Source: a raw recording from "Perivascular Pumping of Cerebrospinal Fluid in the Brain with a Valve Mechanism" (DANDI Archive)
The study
The authors used two-photon microscopy in living mice to image penetrating branches of the middle cerebral artery at two depths (0 and 100 µm), with whisker air puffs to study how blood vessels respond to neural activity. They ask how arterial wall motion relates to cerebrospinal fluid movement along the spaces around these vessels.

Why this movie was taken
It is one of many recordings across mice and depths, not chosen for what it shows, so it may be uneventful. The mouse is a male C57BL/6JRj, 99 days old. The plane is at 100 µm according to the session name; the stock description says 0 µm. FITC dye in the blood makes vessel lumens bright, so bright width reports lumen diameter; the fluid spaces are not labelled. Single grayscale panel: the round profile near the centre is the penetrating artery in cross-section, with other vessels around it. Baseline 0-30 s, air puffs 30-60 s, no stimulus 60-97 s (protocol timing). Each frame averages 33 raw frames (about 0.6 s), so heartbeat pulsation is not resolved. Fixed contrast, gamma 0.8, enlarged 3x; motion and bleaching uncorrected; scale not recorded; may be rotated or mirrored.

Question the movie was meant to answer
Does the artery's lumen diameter differ between baseline, whisker stimulation and the period afterwards, and if so, how and when?

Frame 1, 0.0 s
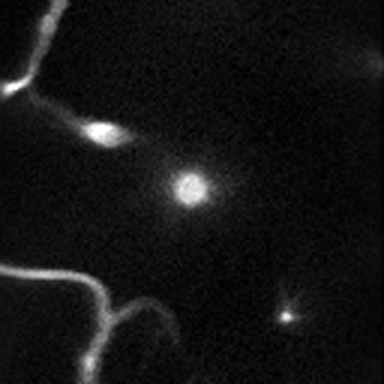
The penetrating artery carries blood from the pial surface down into the cortex, and here it is cut across as a round, FITC-filled lumen. Its diameter is set by a ring of smooth muscle, unlabelled like the fluid space outside it. In other work, arteries at rest hold partial tone, with slow spontaneous oscillations. Whisker deflection activates barrel cortex neurons, and signals from neurons, astrocytes and endothelium relax the muscle within a second or two, so the lumen widens and local flow rises. Because the outer wall borders the perivascular space, that movement could also displace cerebrospinal fluid, which is why the authors track it.

The system is now at baseline, before any air puff. The artery is open and perfused, with a compact, nearly circular lumen that serves as the reference for later change; one frame cannot reveal its tone. Thin branching vessels nearby, probably capillaries or small microvessels, also carry dye, and the oval and point-like profiles are probably vessels passing steeply through the plane. This branching network suits a plane within cortex, supporting the 100 µm label. Tissue between vessels stays dark, so there is no obvious plasma leak; the artery's faint halo is probably out-of-focus lumen light.

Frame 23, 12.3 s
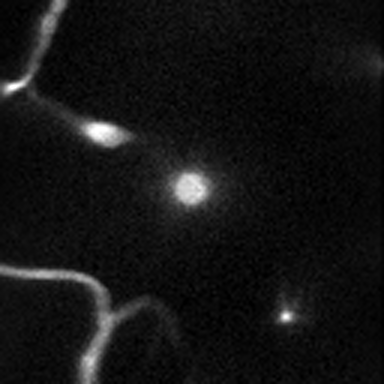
The artery is slowly varying its calibre around a resting level during this stretch of baseline: its FITC-filled lumen stays round, but its width dips slightly at about 4-5 s, is 2-3% larger at 8-10 s, and has partly come back by 12.3 s. The smooth muscle ring is therefore probably making small, slow adjustments of tone against blood pressure. In other work, resting arterioles oscillate at around 0.1 Hz (PMC10676141), a cycle of roughly ten seconds; a swing this slow and small fits that, although one cycle cannot establish a rhythm.

The neighbouring microvessels keep their calibre and branching. The faint curved side branch dims and recovers without a trend, so it probably reflects slight shifts in focal depth or varying numbers of dye-excluding red cells, rather than constriction. The tissue remains dark, again giving no sign of leak. The reference for later change is thus a drifting width rather than a fixed one.

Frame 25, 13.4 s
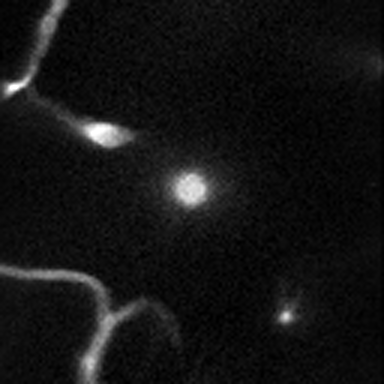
The artery keeps its calibre over this second of baseline: its lumen stays round and equally wide within single-frame scatter of about 1%, so the smooth muscle shows no change in tone. In other work, arterial smooth muscle can begin to relax within about a second, so this interval could catch the start of a fast dilation, but a slow drift would need a longer view.

The capillary fork changes more. The parent capillary loses about a fifth of its brightness before the bend and looks softer, while its side branch brightens by more than a quarter; the oval vessel shifts slightly without clearly swelling. Because the two limbs of the fork change in opposite directions while the artery's width holds, a small movement of the brain relative to the focal plane, perhaps from breathing or posture, is more likely than active changes in the vessels. Redistribution of red cells at the fork could also contribute.

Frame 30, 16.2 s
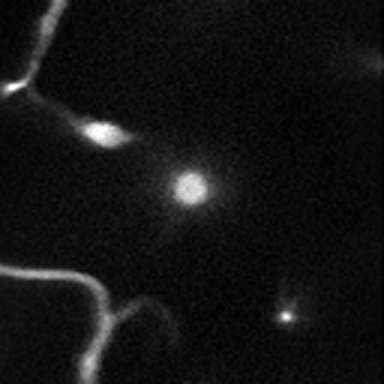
The artery holds its calibre through these three seconds: its lumen stays round and any change in width is under about 1%, with no swing in smooth muscle tone. The interval is too short to follow a slow vasomotion cycle, so this steadiness does not exclude one.

At the capillary fork, the parent vessel regains roughly a quarter of its baseline brightness before the bend and looks crisper, while its curved side branch fades, partly recovers and fades again, with neither path shifting and no progressive narrowing. A small movement of the brain in depth would explain this best, bringing the parent closer to focus while the branch, which probably curves out of the plane, moves away from it. Uneven sharing of red cells at the fork could also contribute, since a branch receiving more cells holds less dyed plasma, but averaging over 0.6 s would blur individual cells. Neither reading requires active constriction of the branch.

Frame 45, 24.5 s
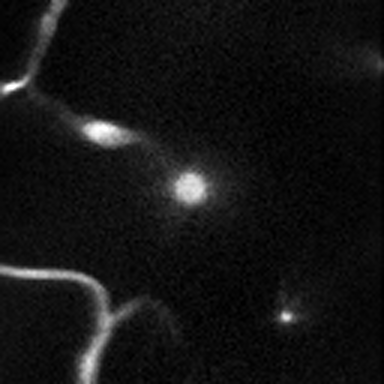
The artery is narrowing slowly across these eight seconds: its lumen stays round but loses about 3% of its width, beyond the roughly 1% scatter between frames. The change is too gradual to see in any pair of frames. Smooth muscle is therefore probably gaining tone late in baseline, without any stimulus, as slow spontaneous tone changes would do; a depth drift along a tapering artery could add to it.

The frames also give new anatomy. A faint dye-filled strand runs from the tapered end of the oval vessel toward the artery, showing weakly around 19 s, fading, and clearest at 24.5 s. The oval is therefore probably the in-focus part of a vessel that arches through the plane, which refines the earlier idea of a separate vessel crossing steeply. Because its other end continues to the capillary junction, it could be a branch feeding capillaries from the artery, although a vessel passing above or below would look similar, and flow direction is unresolved.

The strand's coming and going, with the oval's tip lengthening alongside it, fits small depth movements of the brain better than a branch opening.

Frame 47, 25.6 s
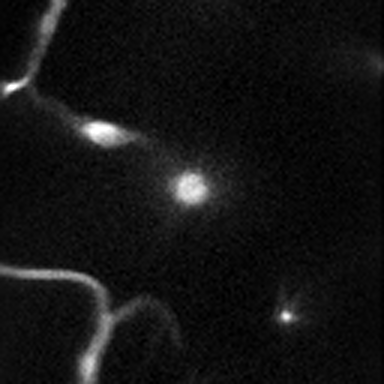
The artery shows no further change in calibre over this second beyond frame-to-frame scatter, with its lumen round and about 3% narrower than the baseline average. Smooth muscle tone is therefore a little raised shortly before the puffs, and the interval is too short to say whether it is still rising.

The capillary fork again varies without changing its layout. The parent capillary loses about a quarter of its baseline brightness before the bend, while the curved side branch weakens at 25.1 s and then partly recovers, its far arm now traceable further round the bend. Over the same second, the strand between the oval vessel and the artery softens into diffuse haze. One structure growing clearer as others fade fits a small depth movement or tilt of the brain, bringing different vessel segments into focus, better than a general change in perfusion. Uneven plasma and red cell content could add to the side branch's flicker. The strand's fading neither confirms nor rules out a connection to the artery.

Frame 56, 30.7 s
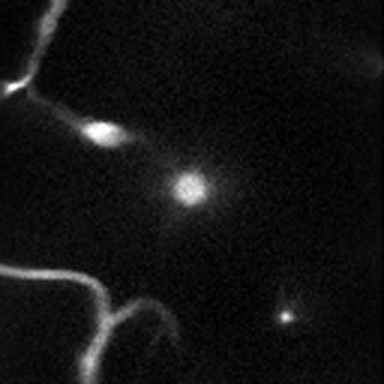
The artery enters the whisker-puff period at its narrowest so far. Its lumen stays round and settles another 1-2% narrower by about 28 s, roughly 8% below its width at 8-10 s, and is still there at 30.7 s. Smooth muscle tone is therefore relatively high just before stimulation, which leaves room to dilate. By protocol timing the puffs began only about 0.7 s ago. In other work, smooth muscle needs roughly a second to begin relaxing visibly, and dilation peaks later, so the lack of widening is expected and does not argue against a response.

The parent capillary dims by about a quarter at 26-27 s and recovers. The curved side branch strengthens at 27.3 s, fades, then returns by 30.7 s, when its far arm appears to split into two faint twigs. A similar hint at 26.8 s suggests a real capillary branch point just outside the focal plane, rather than a path opened by the puffs. Because the branch flickered similarly before stimulation, its latest brightening is probably focal movement or changing red cell content, not recruited flow.

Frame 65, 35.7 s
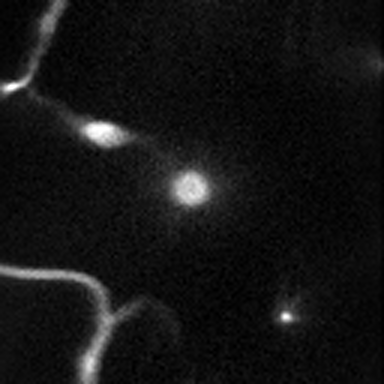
The artery now dilates, a few seconds into the puffs. Its lumen stays round and begins to widen at about 32 s, then reaches 11-12% above its pre-puff width at 35.1-35.7 s, equally along all its diameters. That is a rise of about a quarter in lumen area. This fits smooth muscle relaxing in response to barrel cortex activity: in other work, whisker air puffs dilate penetrating arterioles to a first peak within about 5 s (PMC9780254). The widening is also steeper than any drift during baseline. However, it starts from a constricted state and exceeds the widest baseline width, at 8-10 s, by only about 2-3%, so a spontaneous swing in tone is not excluded by this episode alone.

The capillaries show no matching widening, as expected if contractile muscle around the artery drives the change.

The curved side branch's far arm fades by 35.7 s while the strand near the oval vessel becomes clearer, so the brain has probably shifted slightly in depth. That alone should barely widen a steeply descending artery, unless its calibre varies with depth.

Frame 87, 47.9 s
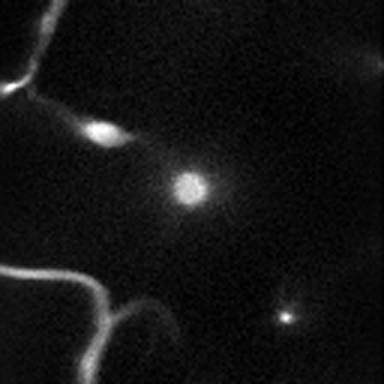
The artery partly constricts again while the puffs continue, but it does not return to its pre-puff width. Its lumen stays round, loses about a third of the dilation by 37.9 s, and eases to a trough at about 42-45 s, still 6-7% wider than just before the puffs. It then widens briefly at about 47 s and is some 8% above the pre-puff level at 47.9 s. The smooth muscle has therefore regained some tone without undoing the dilation. In other work, neuronal calcium in barrel cortex peaks at stimulus onset and gradually declines during 30 s of whisker stimulation (PMC9780254), so an early peak that settles to a lower level is a plausible evoked response. Spontaneous vasomotion could add the smaller swings, and an unmeasured change in arousal could do the same.

The capillaries keep their calibre. The parent dims at 37.9 s and recovers, and the side branch becomes clearer around its bend, again fitting small focal shifts or changing red cell content.

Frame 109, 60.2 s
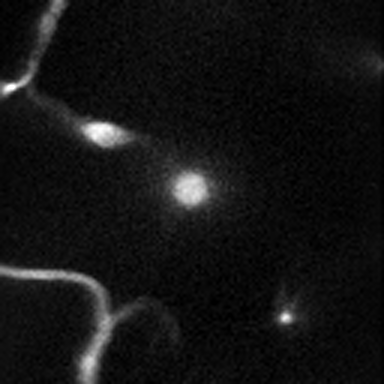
The artery dilates a second time during the puffs, to its widest in the recording so far. Its lumen stays round, widens abruptly at about 50 s and reaches roughly 13% above its pre-puff width at 51-53 s, slightly more than the first peak, and holds most of that until about 56 s. It then narrows over two to three seconds, to 5-6% above the pre-puff level by 59-60 s, before the puffs have ended. The smooth muscle has relaxed strongly and then regained tone. In other work on awake mice, 30 s of whisker puffs produces an early and a larger late dilation, with smooth muscle calcium falling at about 2.5 s and again at 20-30 s, and astrocyte calcium needed for the late part (PMC9780254). The timing here fits, but neither astrocytes nor neurons are reported, and an arousal or movement event or spontaneous vasomotion could also produce it. The edge is softer near 51 s, but all diameters widen and the dye signal in the profile rises, so blur alone is unlikely.

The capillaries do not widen with the artery. The strand from the oval vessel reaches closer to the artery at 58.0 s, then softens, which modestly supports a connection. Faint arms above the point-like vessel suggest that it forks just out of focus.

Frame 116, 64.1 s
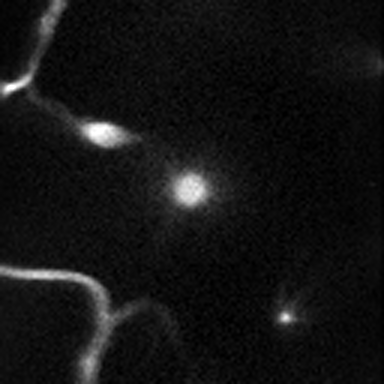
The artery is still slightly dilated as the puffs end and narrows only slowly. Its lumen stays round, about 6% wider than just before the puffs at 60.2 s and about 4% wider by 64.1 s, a loss of some 2% that is small beside the roughly 1% scatter between frames. In other work, arterial smooth muscle regains tone over several seconds once stimulation stops, sometimes overshooting into a brief constriction. A gentle return of tone is consistent with this; no overshoot appears so far. Most of the latest dilation had already reversed in the last few seconds of stimulation, so there was little left for the end of the puffs to reveal.

The parent capillary dims around and below its fork while the stretch before the bend stays bright. Its layout holds, so a small tilt in focus or more dye-excluding red cells in that segment is likelier than constriction. The strand from the oval vessel shows nearer the artery at 60.8 s, then softens again, adding little to the case for a connection.

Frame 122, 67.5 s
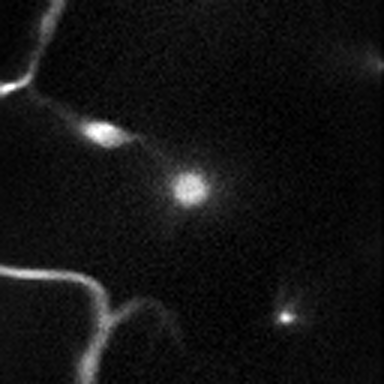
The artery holds its calibre about 7.5 s after the puffs: its lumen stays round and equally wide from 64.1 to 67.5 s, within frame-to-frame scatter. It sits close to its average baseline width, yet still about 4% wider than in the constricted moments just before stimulation. The smooth muscle has therefore regained most of the tone lost during the puffs; whether the remainder is a slow recovery or a different resting tone cannot be told, because baseline itself drifted by more than this.

The strand from the oval vessel sharpens abruptly at 67.5 s into a thin line running from its tapered tip into the artery's halo. This makes a branch between artery and capillary junction more plausible, though the halo hides any join and a vessel passing above or below remains possible. In the same frame, the oval's opposite arm softens toward the junction and the vessel at the field's edge becomes clearer. These mixed changes fit a small depth shift or tilt of the brain better than newly opened flow.

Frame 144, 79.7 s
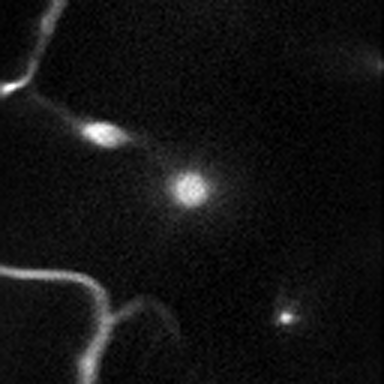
The artery narrows by about 2% to roughly 74 s, then widens by 3-4% at about 77-79.7 s, 17-20 s after the puffs ended. Its lumen stays round throughout. The rise lasts only about three seconds and is well under half the size of the dilation near 35 s, but it spans several successive frames and so is probably more than scatter. A small relaxation without a puff fits spontaneous vasomotion. It shows that tone in this artery can swing by a few percent on its own, though not that the much larger widenings during the puffs were spontaneous. A small depth shift could also contribute if calibre varies along the artery.

The capillaries show no matching widening. The strand from the oval vessel loses its sharp line by 69.7 s and returns only as haze, while the side branch's far arm comes and goes independently. These reversals again fit small focal shifts better than changing perfusion, and the strand's join to the artery remains unproven.

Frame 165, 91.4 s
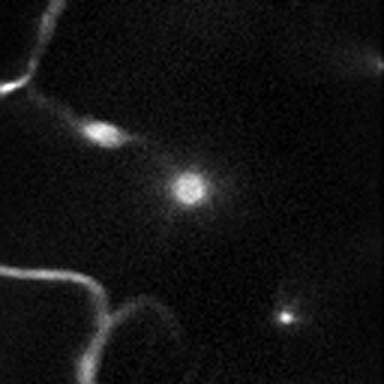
The artery loses the small widening of 77-79.7 s within about a second, then narrows gradually. Its lumen stays round, reaches its narrowest since the puffs at about 86-88 s, within 1-2% of the constricted pre-puff width, and is some 3% wider again by 90-91.4 s. The smooth muscle has therefore regained nearly the tone it had just before stimulation by about 27 s after the puffs, and then eased slightly. These few-percent swings fit slow spontaneous changes in tone. No undershoot below the pre-puff width is evident, and neither swing approaches the two dilations during the puffs.

The capillary side branch is clearest around its bend at 85.9 s, when faint twigs reappear beyond its far arm, supporting a real branch point just outside focus. It then softens by 91.4 s while keeping its course, again probably through small depth shifts or changing red cell content rather than constriction.

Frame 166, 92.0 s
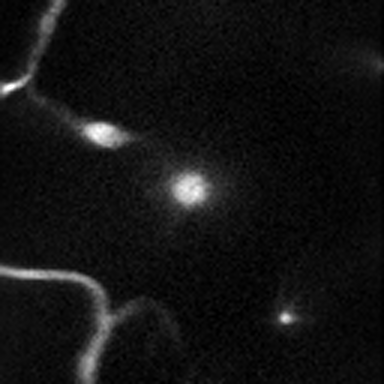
The artery shows no real calibre change over this 0.6 s: its lumen stays round and its width differs by less than single-frame scatter, so smooth muscle tone is steady. About 32 s after the puffs, it is close to its average baseline width, with no delayed dilation or constriction under way.

The capillary fork keeps its layout and width. The side branch stays faint, while the parent stays filled and brightens around the fork, so that it looks more even. The strand between the oval vessel and the artery softens, as does the vessel at the field's edge, while the oval's arm toward the capillary junction becomes a little clearer. This mixed pattern again fits a small tilt or depth shift of the brain. Uneven red cell content could add to the brightening at the fork, but nothing here points to constriction or lost flow.

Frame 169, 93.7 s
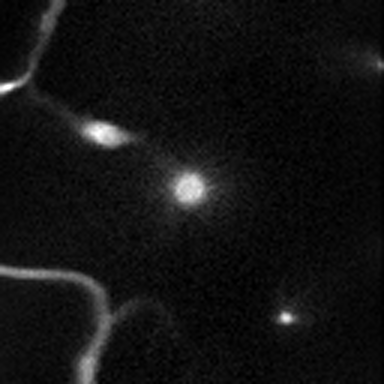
The artery shows no established change in calibre by 93.7 s, about 34 s after the puffs: its lumen changes little through 93.1 s, then looks 1-2% narrower in a single frame. That is close to the scatter between frames. Smooth muscle regaining some tone would narrow the lumen, but so would less brain movement within the averaged frame, so this frame alone does not support a late constriction.

The parent capillary dims by almost a third before its bend at 93.7 s while keeping its course and width, and the side branch falls to its faintest so far around the bend and far arm. Meanwhile the oval vessel's tip lengthens toward the artery and the vessel at the field's edge sharpens. These opposite changes again fit a small depth shift or tilt, with red cell content possibly adding to the capillary's dimming, rather than a general fall in perfusion.

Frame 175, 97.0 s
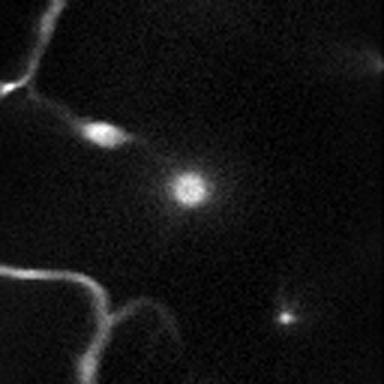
The artery does not sustain the slight narrowing of 93.7 s: its lumen is wider again in the next frame and within about 1% of its average baseline width at 97.0 s. A late constriction is therefore not supported, and smooth muscle tone shows no lasting shift in this interval, up to 37 s after the puffs.

The parent capillary brightens in patches before its bend, at 94.8 s and again at 97.0 s, without widening. Patches that change within one vessel suggest uneven red cell and plasma content, because a small focal shift should affect neighbouring stretches more evenly. The side branch regains its far arm by 97.0 s, so it remains perfused. It is nevertheless about a quarter dimmer than in baseline, while the vessel at the field's edge has not dimmed, so the brain has probably drifted slightly in depth.

Across the recording, the artery dilated twice during the puffs, to about 12% and 13% above its pre-puff width, and then returned gradually toward a resting calibre that had itself drifted by about 8% before them. The first peak's timing fits an evoked response; the cause of the second is less certain, and one trial cannot separate it from spontaneous tone changes.

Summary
A penetrating artery carries blood into cortex, and its smooth muscle ring sets the lumen diameter. In other work, active neurons relax this muscle within seconds, and the moving wall may displace fluid around the vessel. Here FITC shows only the lumen.

The artery's tone was never quite still. In baseline (0-30 s) the lumen was widest at 8-10 s, then narrowed by about 8% to its narrowest just before the puffs. From about 32 s it widened by 11-12% to a first peak at 35.1-35.7 s, eased to 6-7% above the pre-puff width by 42-45 s, and widened again at about 50 s to a larger peak of roughly 13% at 51-53 s, mostly held to 56 s. It had fallen to 5-6% by 59-60 s. After the puffs it returned slowly, with a 3-4% rise at 77-79.7 s, and came within 1-2% of the pre-puff width at 86-88 s, without an undershoot. The narrowing at 93.7 s was scatter.

The capillaries kept their layout and did not widen with the artery. Their flickering brightness probably reflects small depth shifts and varying red cell content; the curved side branch faded by about a quarter over the recording, probably through slow focal drift. No plasma leak was evident.

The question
Yes: the lumen was wider during the puffs, averaging about 3% above the whole baseline mean and 7% above the last 5 s before stimulation, with two peaks (about 35 and 51-56 s). Afterwards it averaged about 1% below the baseline mean. The first dilation is probably evoked: it begins about 2 s into the puffs, rises faster than any baseline change, and in recordings from four of five other mice of the dataset the artery also widened at 33-37 s. The second is less certain, because later peaks fall at different times in those mice and one of them dilated without a puff. The baseline swing also limits the claim: the first peak exceeds the widest baseline width by only 2-3%, the second by about 4%. In other work, single-trial arteriole responses are often hardly larger than resting fluctuations (PMC8270975), so repeated trials are needed. Wall-driven fluid movement cannot be judged here.

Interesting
1. The artery dilated twice during one 30 s stimulus. In awake mice, sustained puffs give an early and a larger late dilation, the late part depending on astrocyte calcium (PMC9780254). The late peak here, 21-26 s into the puffs, fits, although it reversed before the puffs ended. Confidence is high for two peaks, low for the mechanism. Repeated trials with astrocyte calcium imaging, and movement or pupil monitoring, would test it.

2. The artery constricted slowly for about 20 s before the puffs. A vessel that starts with more tone has more room to dilate, so response size may depend on the moment of stimulation. Confidence is moderate for the drift, low for its effect. Sorting many trials by pre-puff diameter would test it.

3. The oval vessel may be part of a branch linking the artery to a capillary junction: a faint strand runs between them (24.5 s; sharpest at 67.5 s), and averaged over the recording it reaches the artery's margin. If so, its first segment could control capillary inflow. Confidence is good for the strand, low to moderate for the join. A depth stack, line scans for flow direction and a smooth muscle label would test it.

